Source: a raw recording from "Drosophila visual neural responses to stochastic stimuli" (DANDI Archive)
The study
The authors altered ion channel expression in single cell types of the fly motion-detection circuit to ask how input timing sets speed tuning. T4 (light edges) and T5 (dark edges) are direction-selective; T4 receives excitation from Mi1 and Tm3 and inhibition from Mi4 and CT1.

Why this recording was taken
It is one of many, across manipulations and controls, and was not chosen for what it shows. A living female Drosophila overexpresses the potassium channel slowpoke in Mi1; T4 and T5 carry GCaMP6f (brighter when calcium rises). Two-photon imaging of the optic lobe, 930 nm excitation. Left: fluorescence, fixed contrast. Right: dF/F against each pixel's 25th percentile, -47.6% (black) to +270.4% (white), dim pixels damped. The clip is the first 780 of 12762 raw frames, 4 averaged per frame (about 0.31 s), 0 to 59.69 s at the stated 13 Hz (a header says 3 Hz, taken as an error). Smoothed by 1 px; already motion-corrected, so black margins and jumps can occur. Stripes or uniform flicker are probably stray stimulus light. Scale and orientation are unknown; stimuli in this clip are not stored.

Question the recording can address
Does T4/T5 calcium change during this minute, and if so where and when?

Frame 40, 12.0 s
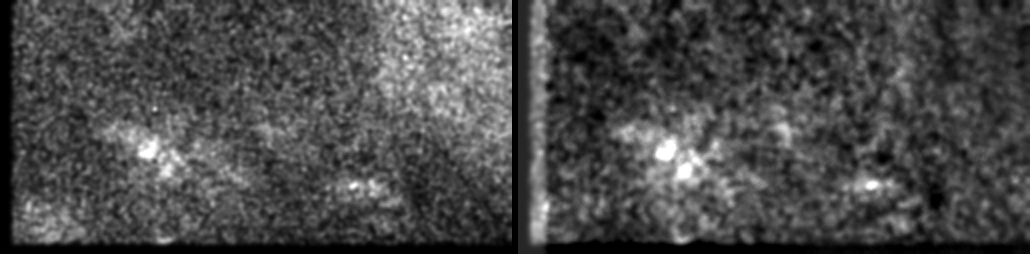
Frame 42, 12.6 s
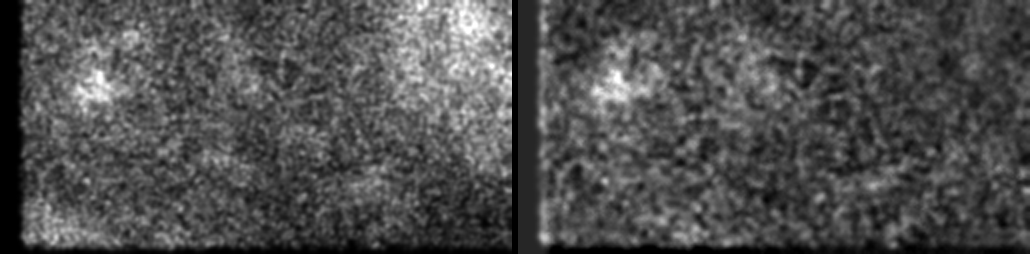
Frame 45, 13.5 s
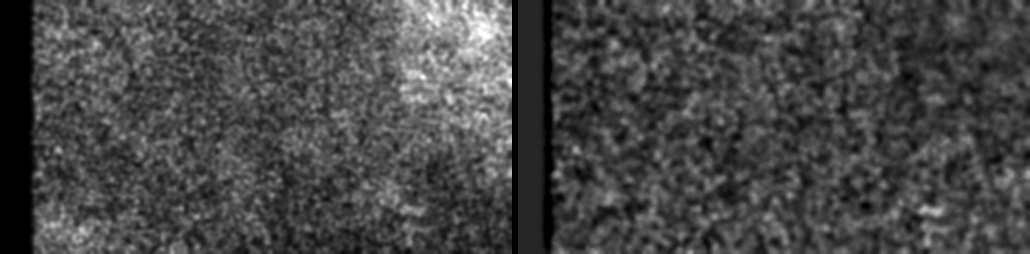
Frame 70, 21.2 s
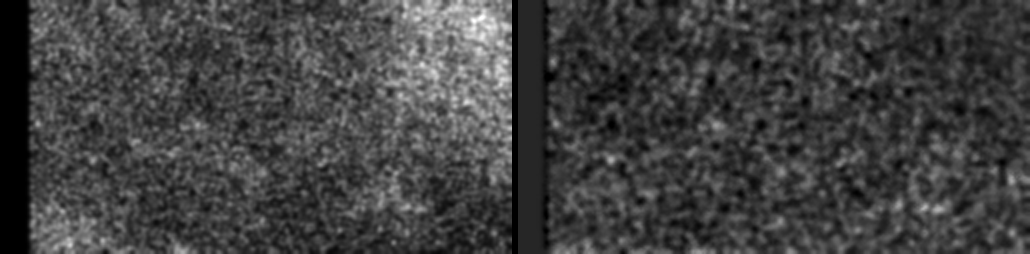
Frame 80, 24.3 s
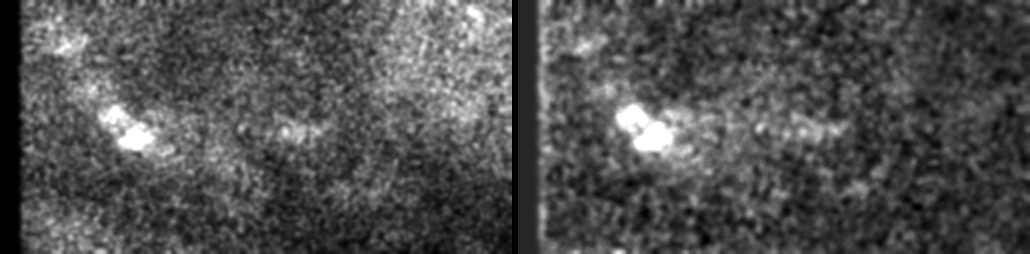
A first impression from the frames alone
Sweeps reverse direction and move to a neighbouring strip. Seen: calcium steps from neighbour to neighbour one way along one strip at 11.4-12.9 s and 23.4-24.9 s. At 33.5-34.8 s and 45.5-46.8 s it steps the opposite way along an adjacent strip, and a group beside them reverses its order too. Known: T4/T5 cells of opposite preferred direction send axons to adjacent lobula plate layers. Inference: this may be direction opponency seen as a switch between layers within one plane, while the side group mixes both directions or is less selective in this Mi1-slowpoke fly.

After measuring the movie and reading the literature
Opposite motion lights up two neighbouring nerve layers
In a fly's visual motion centre, calcium swept one way along one strip of nerve endings in two bouts and the opposite way along the strip beside it in two later bouts, as expected if neighbouring layers report opposite directions of motion.

The tests that would settle this, a stimulus log, a layer marker and a scorable untreated control, are missing. What follows is one fly, measured, with one clear repeat.

T4 and T5 neurons report the direction of moving light and dark edges, and their axons end in four stacked lobula plate layers, each for one direction. The first reader saw calcium sweep one way along one strip and later the opposite way along its neighbour. This holds in 4 of 4 complete bouts. In the first two the lower strip lights up from lower right to upper left (rho -0.97, -0.95). In the next two the upper strip lights up in the opposite order (+0.96, +0.95). The response bands lie about 20 native pixels apart, and each strip answers its own direction at least about twice as strongly. The group beside them answers both about equally and reverses its order in all four.

Could processing have made this? Averaging four raw frames and smoothing blur timing and edges but cannot reverse an order. The dF/F baseline comes from this clip alone, so sustained hot spots are understated. The shared normalisation cannot move a sweep between strips. Motion correction can, but the strip area itself shifts by only 0-2 pixels between pre-bout epochs, and the offset is there without my re-registration. The excerpt ends as a fifth bout starts on the lower strip, so its direction is unknown.

Some measurements go against a clean reading. The strip of the other direction shows a weak response in every bout, in matching order in three of four. It has no peak of its own, so spill and noise floor are likely. Image similarity over the left half falls to 0.57 between epochs, so a small focus change is possible.

Among five other movies, the strip switch is clear in one, Mi4 cacophony RNAi, although one of its bouts gives only rho 0.43. A Mi4 tetanus toxin fly reverses order without clean separation. Two Mi1-slowpoke flies reverse only in coloured maps, and the transgene control cannot be scored. Bout times recur in four of five, which points to a shared stimulus.

The best explanation is retinotopic activation of adjacent lobula plate layers with opposite preferences, as published; layer identity is inferred. The side group is probably dendritic neuropil, since the Mi4 toxin fly has a similar two-way band. Opponency, in the sense of subtraction, was not tested. The result is sound and not new.

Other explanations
1. Lateral shift of the plane (about 2%). For: the sample jerks by up to 5 px during sweeps. Against: local registration of the strip area gives 0-2 px between pre-bout epochs, the offset is about 20 px with or without re-registration, and bout 5 starts on the first strip.
2. Depth shift exposing other terminals (about 5%). For: left-half correlation falls to 0.57-0.84, partly because persistent hot spots come and go. Against: correlation within the lower strip area stays 0.83-0.87 before each bout, the side group reverses order without moving, and another fly does the same.
3. Stray stimulus light or line artefact (under 1%). Against: signals follow oblique anatomical strips and peak at dF/F of 2-3.
4. Spontaneous waves (under 1%). Against: bout times shared across four of five other flies.
5. Side group unselective because of Mi1-slowpoke (about 5%). For: index near zero; no untreated fly to compare. Against: in the Mi4-TNT fly a separate band also responds both ways in reversed order.
6. Weak response in the strip of the wrong direction: real null-direction response or spill. No separate peak appears there, so spill plus the noise floor is the simpler reading (about 75%); not settled.

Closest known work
Nearest: PMC5582866 (Haag 2017; passages read). T4/T5 project to four lobula plate layers (1 front-to-back, 2 back-to-front, 3 up, 4 down); neurons within a layer share nearly one preferred direction; layer selectivity is about 0.8 for gratings and similar for ON/OFF edges. Same: calcium imaging, neighbouring layers with opposite preference. Differs: known stimuli, no channel manipulation, higher selectivity than the roughly 0.4 here (mine is from peak values, uncorrected for spill).
PMC7069908 (review; passages read): a different direction in each layer (Maisak 2013), adjacent layers opposite, T4 dendrites in medulla layer 10 and T5 dendrites in posterior lobula.
PMC5047565 (passages read): gratings in four directions activate specific sublayers.
PMC13211874 (passages read): selectivity by layer after C2/C3 block; a different perturbation.
PMC8769539 (not opened; abstract opening): T4/T5 population tuning to global motion.
What is left as new: only the raw view of one Mi1-slowpoke fly, with no new principle.

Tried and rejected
Lateral drift as the source of the offset: rejected by two registrations and the bout 5 position. Noise: no false sweep in quiet windows. Speed by direction: about 0.6-1.0 s per 100 px, too coarse at 0.31 s per frame. Tracking in 15983017 under strict thresholds gave 1, 0, 0, 0 usable points, so that movie is not counted as a measured repeat. 15983295 and 15982306 were too sparse. A second response peak in the strip of the wrong direction: not found. Source paper: not accessible.

